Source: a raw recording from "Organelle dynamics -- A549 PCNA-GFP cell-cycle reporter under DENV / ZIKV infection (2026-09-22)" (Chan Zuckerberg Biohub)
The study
Live A549 human lung adenocarcinoma cells, endogenously tagged with PCNA-GFP (a reporter of DNA replication foci and so of S phase), were left uninfected or given dengue or Zika virus at MOI 5 and imaged in 3D on a combined label-free and light-sheet microscope. 70,000 cells were seeded per well.

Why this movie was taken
It is one of 28 fields from the Zika well (C4) in a systematic collection made to follow cell-cycle state and cell appearance during infection; matching fields exist for uninfected (C2) and dengue (C3) wells. It was not chosen for what it shows and may be uneventful. Left: PCNA fluorescence (white), a projection that may not span the full cell depth, gamma 0.55, brightest parts may saturate. Right: label-free phase of the same field, one plane. 0.227 µm per pixel; 91 frames, 30 min apart, from 3 h to 48 h after infection; no clock or scale bar is visible in the frames supplied. Virus was added before filming began. No channel reports which cells are infected. Bleaching, drift and focus are uncorrected. Fields of one well can overlap, so they are not independent replicates.

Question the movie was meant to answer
How, if at all, do PCNA signal, cell division, cell shape and cell survival change over time in a Zika-exposed culture?

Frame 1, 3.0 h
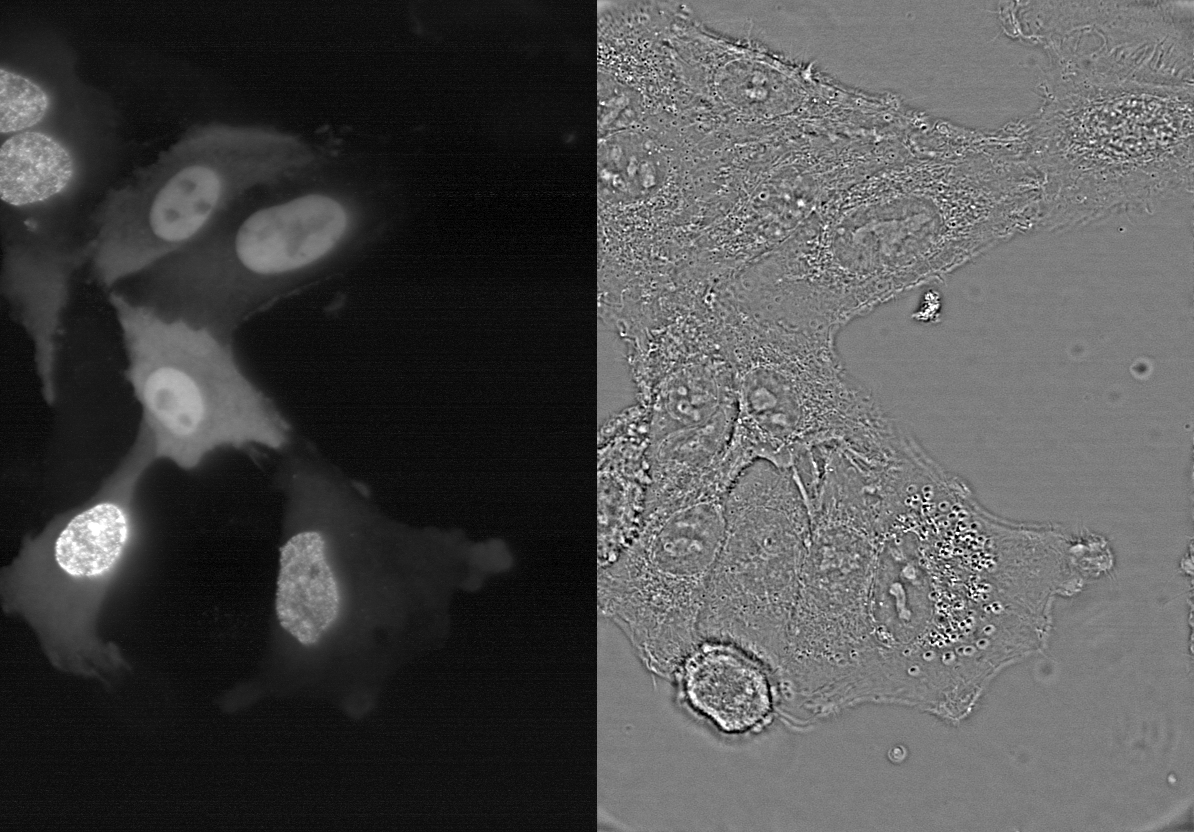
These A549 cells are spread lung epithelial cells that normally cycle through G1, S, G2 and mitosis. PCNA is the sliding clamp that holds DNA polymerase on its template: in G1 or G2 it is diffuse in the nucleus and excluded from nucleoli, and in S phase it gathers at replication sites. Zika, by contrast, enters by endocytosis and copies its RNA on ER membranes in the cytoplasm, so any effect on the cell cycle must come through host signalling, viral proteins or stress. The movie asks whether replication, division and survival change as infection proceeds.

At 3 h the culture is attached and cycling asynchronously. Four of the seven nuclei with clear PCNA signal are speckled, so they are replicating DNA; the brightest, with coarser clumps, is probably further into S. The other three are smooth with dark nucleoli, so in G1 or G2. Phase shows further nuclei without detectable PCNA-GFP, so the reporter follows only some of the cells.

One S-phase cell carries a cluster of round vesicles or lipid droplets beside its nucleus, and one PCNA-dim cell is rounded, either mitotic or detaching. From other work, viral output is still minimal this early, so neither can be assigned to Zika.

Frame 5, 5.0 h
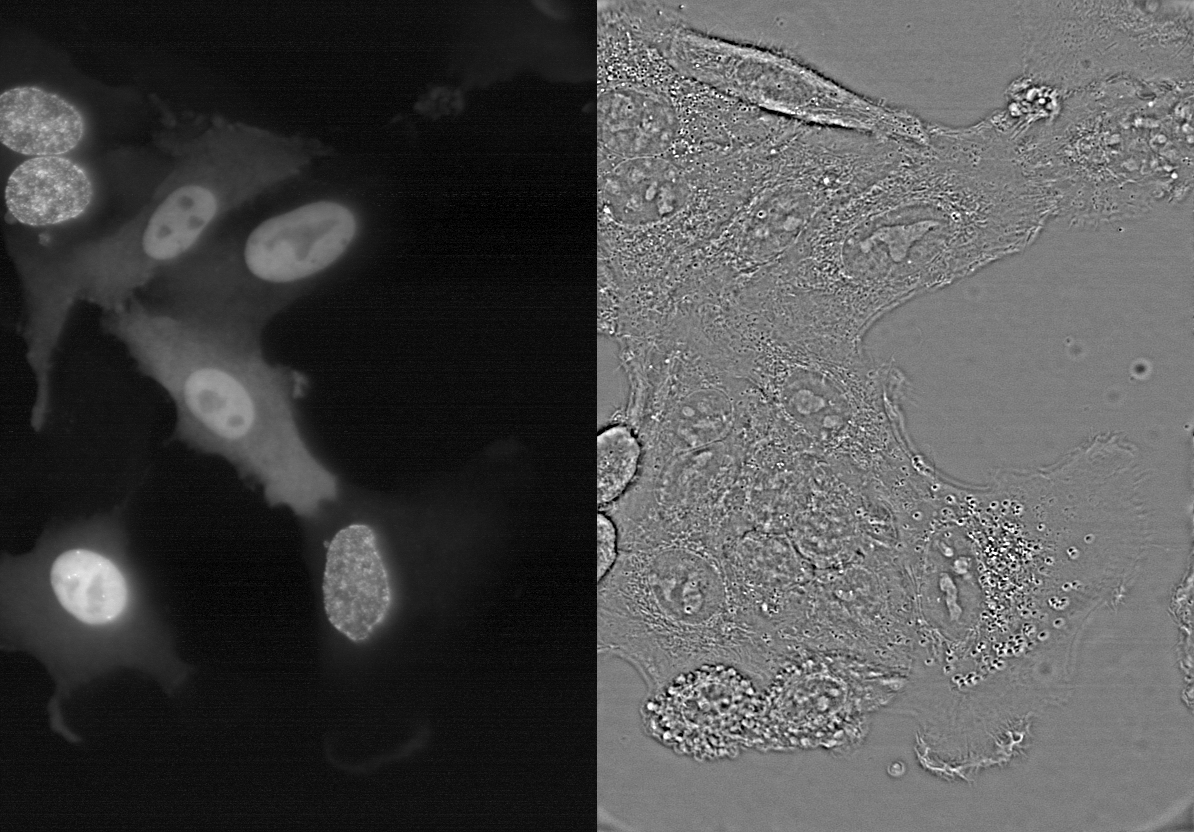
The brightest S-phase cell finishes replicating its genome. Its PCNA condenses from dense clumps into discrete foci at 4 h and a few large ones at 4.5 h, as expected when late-replicating heterochromatin is copied. By 5 h the nucleus is almost smooth, with dark nucleoli and only pinpoint foci left, so most clamps have probably been unloaded as the cell enters G2. The vesicle-laden cell and the paired nuclei stay finely speckled, still in S; the three smooth nuclei do not change phase.

PCNA-dim cells are dividing too. The rounded cell at 3 h is replaced by two adjoining cells at 3.5 h, favouring mitosis over detachment, though the pair is still blebbed at 5 h, so slow respreading or early damage is possible. Beside the vesicle-laden cell, another rounds up, several rounded cells follow at 4 h, and these have flattened by 5 h, fitting completed division. Virus exposure has therefore not stopped S-phase completion or, probably, mitosis here.

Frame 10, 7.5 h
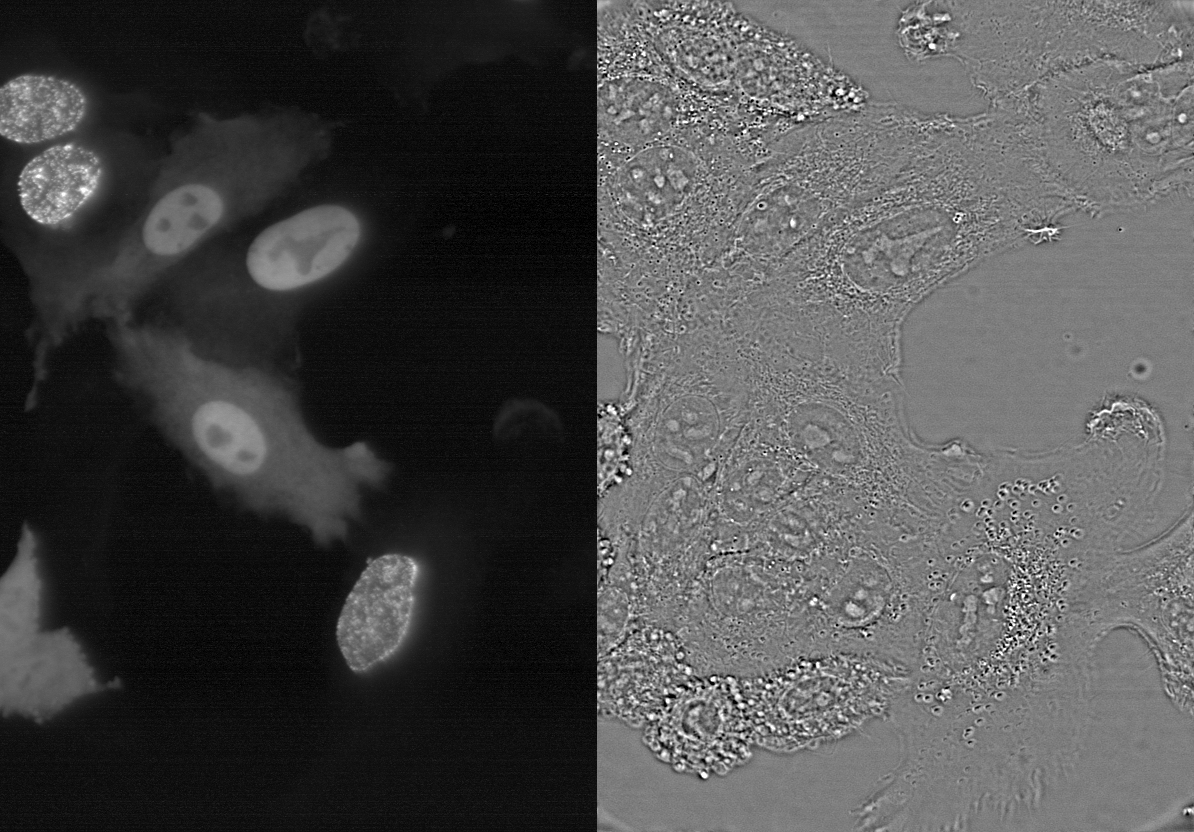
The cell that was finishing replication goes through G2 and divides. Its last PCNA foci are gone by 5.5 h, its nucleoli fade by 6 h, as in prophase, and by 6.5 h two blebbed daughters lie side by side. G2 thus lasted no more than about 1.5 h, not far from the roughly 2 h measured by the same loss of foci in HeLa cells (PMC3447815), so nothing suggests a G2 delay. PCNA now fills the daughters without a distinct bright nucleus: nuclear envelope breakdown released it, and it has not visibly reconcentrated an hour later as they respread.

A PCNA-dim spindle-shaped cell rounds at 5.5 h and is two blebbed daughters at 6 h. Blebbing therefore accompanies normal division here, weakening the damage reading for the earlier pair, though they remain granular while slowly spreading.

The paired S-phase nuclei gain brighter, coarser foci, especially one, and the vesicle-laden cell's foci increasingly mark its nuclear rim, fitting progress towards mid or late S. The three smooth nuclei are unchanged. Nothing visible yet suggests a Zika-induced block.

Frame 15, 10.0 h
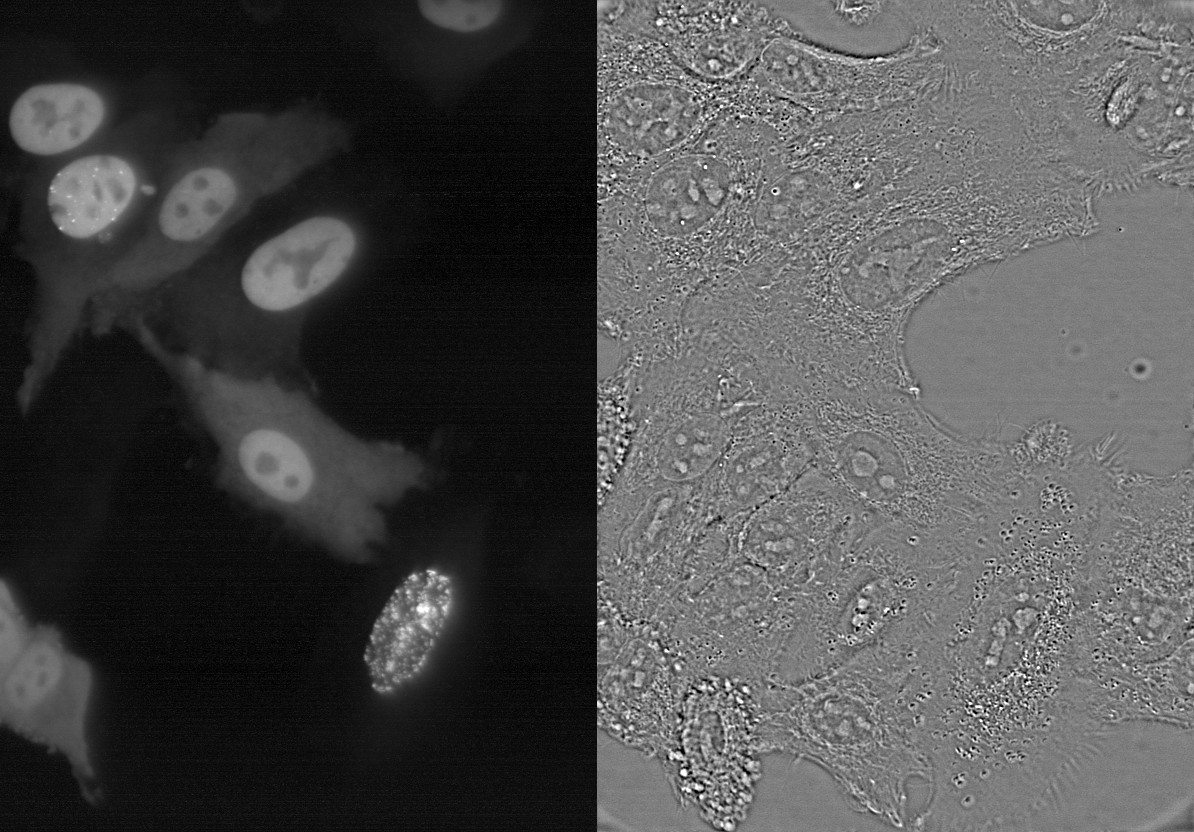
The paired S-phase cells finish replicating their genomes. In the upper nucleus, fine PCNA speckles coarsen into separate foci by 9 h and are nearly gone at 9.5 h. The lower nucleus keeps large late-S foci until 9.5 h, then becomes mostly smooth with pinpoint remnants at 10 h. As the last sites finish, clamps are probably unloaded and PCNA disperses through the nucleoplasm. The close timing would suit sister cells. Small PCNA-positive bodies beside the lower nucleus could be micronuclei. The vesicle-laden cell lags, still replicating with brighter, coarser clusters.

The PCNA-positive daughters respread, and dim nuclei with nucleoli become visible, so PCNA import is resuming, though much remains cytoplasmic. The PCNA-dim daughters from 6 h flatten, as does one granular cell near the bottom, favouring recovery from mitosis over damage; its neighbour stays rounded.

The three smooth nuclei have not changed phase for 7 h, making ordinary G2 less likely than G1 or arrest. Infection status remains unknown.

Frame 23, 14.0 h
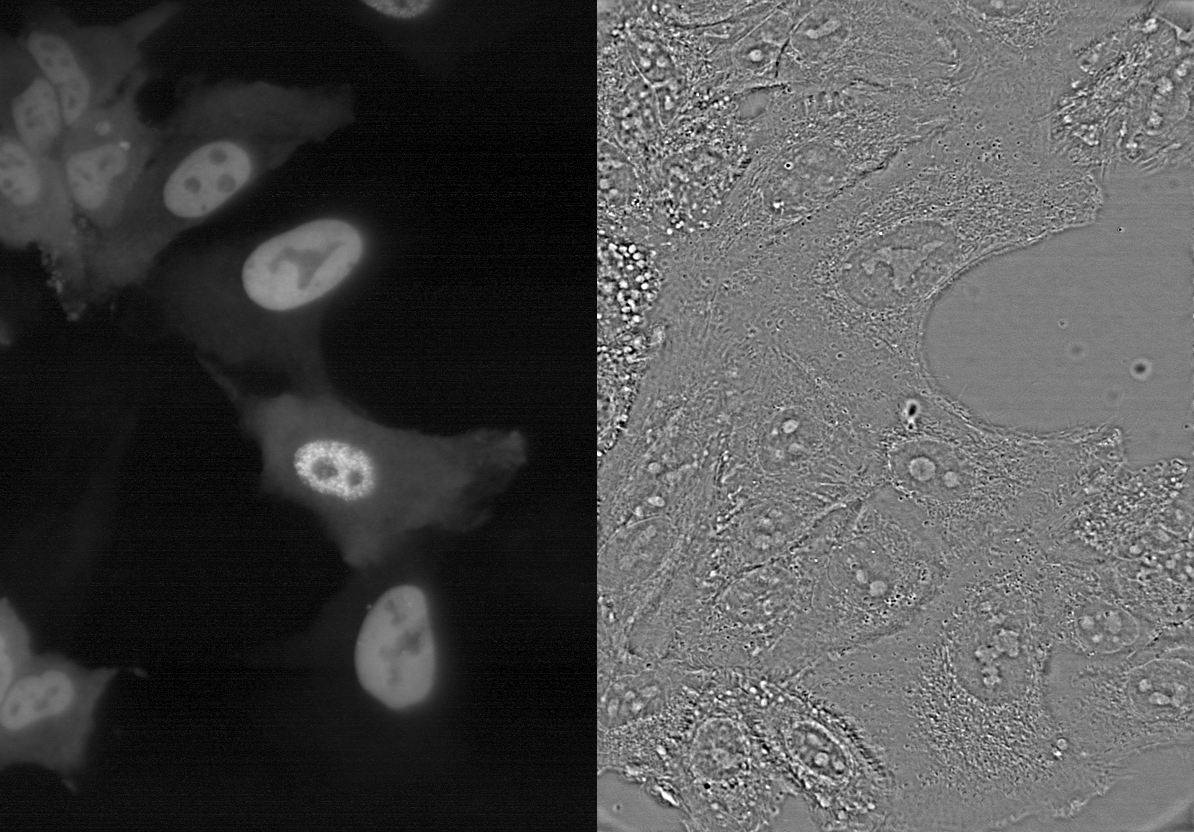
The paired cells both enter mitosis after a short G2, so two more genomes that finished replicating here are divided. The upper cell is a sphere with a dark chromosome bar at 11 h and has split by 11.5 h. The lower rounds, with PCNA filling the cell after nuclear envelope breakdown, stays rounded to 12.5 h and has cleaved by 13 h. Four dim daughter nuclei now lie in PCNA-rich cytoplasm, consistent with gradual re-import. Small PCNA-positive bodies persist beside one daughter nucleus; whether they are micronuclei is unproven. A PCNA-dim cell at the right edge also rounds and divides.

One long-smooth nucleus, with two nucleoli, is still smooth at 12.5 h and densely speckled by 13 h: it was in G1 and has entered S, so arrest is ruled out for this cell. The other two remain unresolved.

The vesicle-laden cell loses its many foci between 10.5 and 11.5 h, as clamps are released, probably at S-phase exit, though aborted replication would look similar. It remains in interphase with fewer large vesicles. No Zika-specific block or death is evident.

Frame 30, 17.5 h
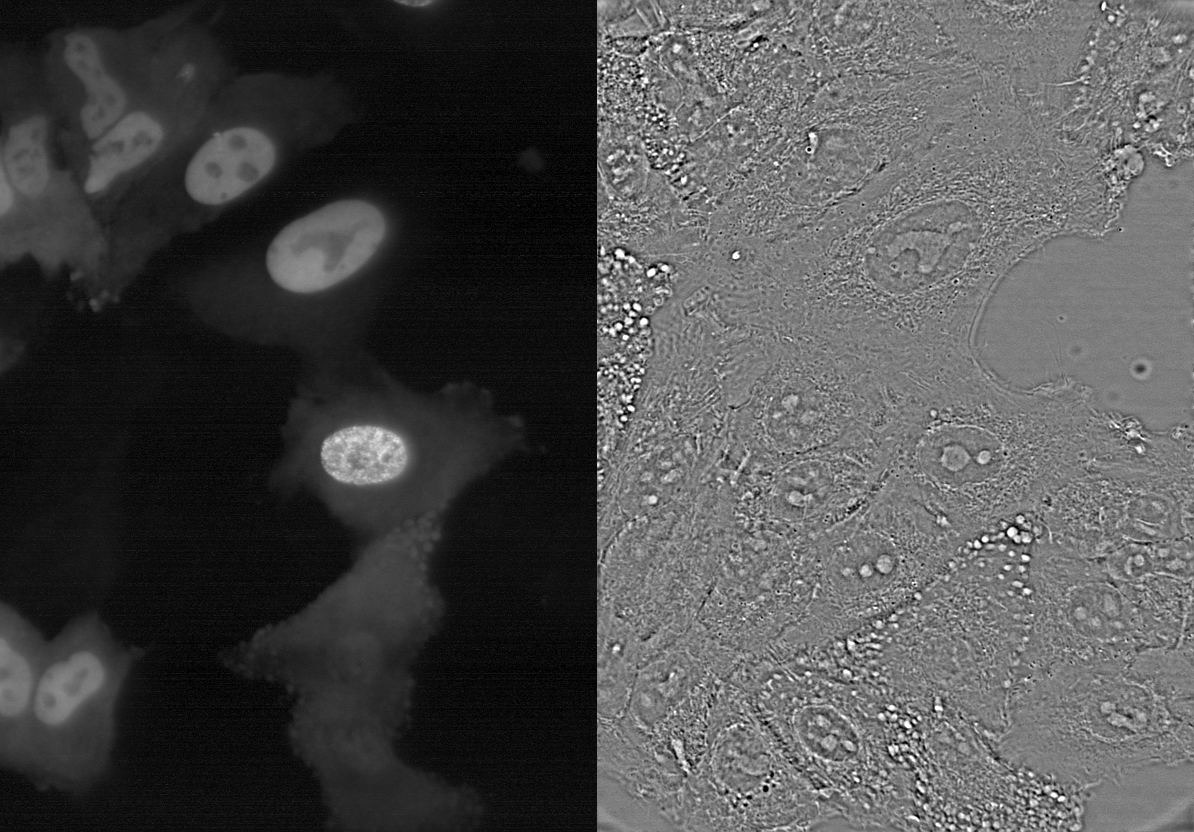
The formerly vesicle-laden cell goes through mitosis. Its smooth nucleus is intact at 15.5 h; by 16 h nuclear envelope breakdown has spread PCNA through a retracted cell still tethered by fibres, and by 16.5 h a cleavage furrow separates two blebbing daughters. They respread quickly by 17 h, with cortical blebs lingering at their margins and only a faint nucleus showing at 17.5 h, so PCNA re-import has barely begun. The cell can be followed without a break since its foci disappeared, so G2 lasted about 4 to 5 h, and its earlier loss of foci was completed replication, not abortion.

The newly replicating neighbour stays in S. Its PCNA foci become denser around and over the nucleoli, fitting progress beyond early S.

The earlier daughters have clearer smooth nuclei with nucleoli, fitting G1 as PCNA is re-imported. The two remaining smooth nuclei have been unchanged for 14.5 h, so long G1 or arrest is still open. Division thus continues, and no death is evident.

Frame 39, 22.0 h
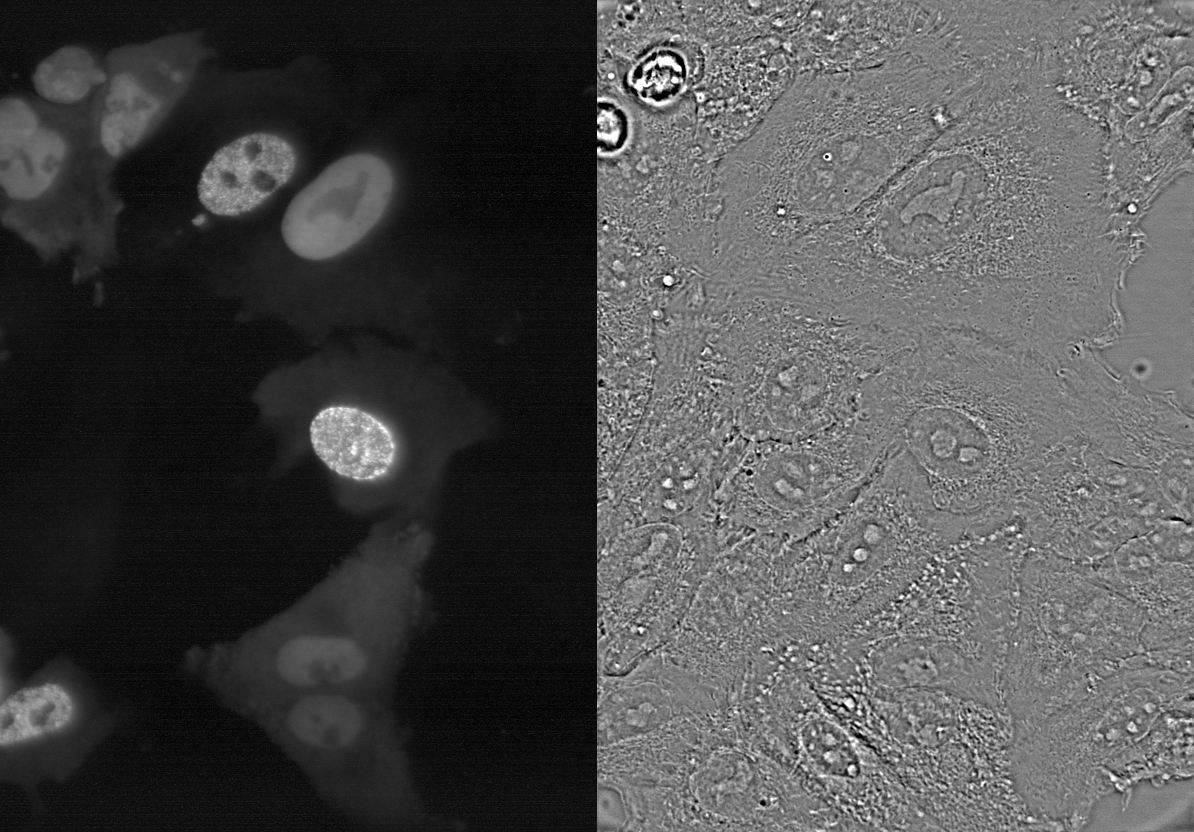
More G1 cells start replicating their DNA, while the first probable deaths appear. The smooth nucleus with three nucleoli fills with PCNA foci between 18.5 and 19 h, so it was in long G1 rather than permanent arrest. The lower-left pair follows, one nucleus at 18.5 h and the other at 19.5 h. They are the daughters born at 6.5 h, so their G1 lasted about 12 to 13 h, and they entered S an hour apart. The earlier S-phase cell now loads PCNA along its nuclear rim and nucleoli, fitting mid-S after about 9 h. Only the large nucleus stays smooth.

At upper left, a PCNA-positive cell, probably a recent daughter, blebs violently at 18 h. By 20 h it and a neighbour are small, round and refractile, and neither respreads by 22 h. Another mitosis so soon is unlikely, so apoptosis is the better reading. Zika is a possible cause, but faulty chromosome segregation could do the same.

The daughters from 16.5 h re-import PCNA, but their nuclei lie close within one apparent outline, so failed cytokinesis or overlap is possible. A PCNA-dim cell at lower right rounds at 20.5 h and has flattened by 22 h, probably after dividing.

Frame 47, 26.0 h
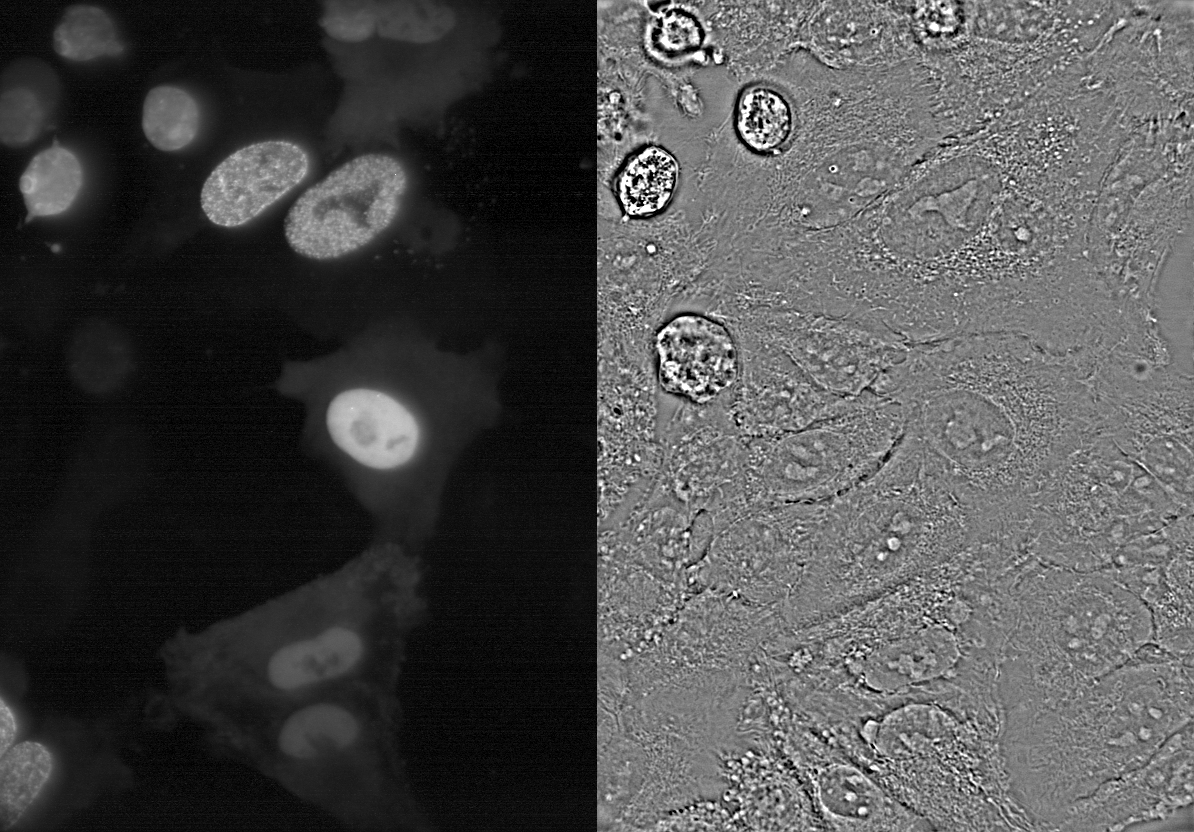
Cell death spreads while neighbouring cells keep copying their DNA and dividing. Two upper-left cells, probably earlier daughters, have smooth interphase nuclei at 22.5 h, then bleb violently at about 23.5 and 24 h. A PCNA-dim cell to their lower right does the same at 24 h. All three stay rounded and granular to 26 h, and the PCNA-positive cells showed no intervening S phase, so apoptosis fits better than mitosis. The clustered timing suits advancing Zika infection, and uninfected fields filmed alike show little such death by now, but no marker shows that these cells are infected.

A PCNA-positive cell at the top edge rounds at 24.5 h and is blebbed and respreading by 25 h, with a nucleus re-forming by 26 h: it has divided despite the deaths nearby.

The central cell completes S phase: PCNA gathers into coarse foci at 24 h, only rim foci remain at 24.5 h, and the nucleus is smooth by 25 h, after roughly 12 h of replication. The large smooth nucleus gains its first foci at 23 h and is densely speckled by 23.5 h, so it was in long G1, not permanent arrest.

The lower paired nuclei stay smooth, and one is now crescent-shaped. Zika gathers ER into a compartment beside the nucleus in other cells (PMC10754076), which might press on it, but lobed nuclei also occur in uninfected fields.

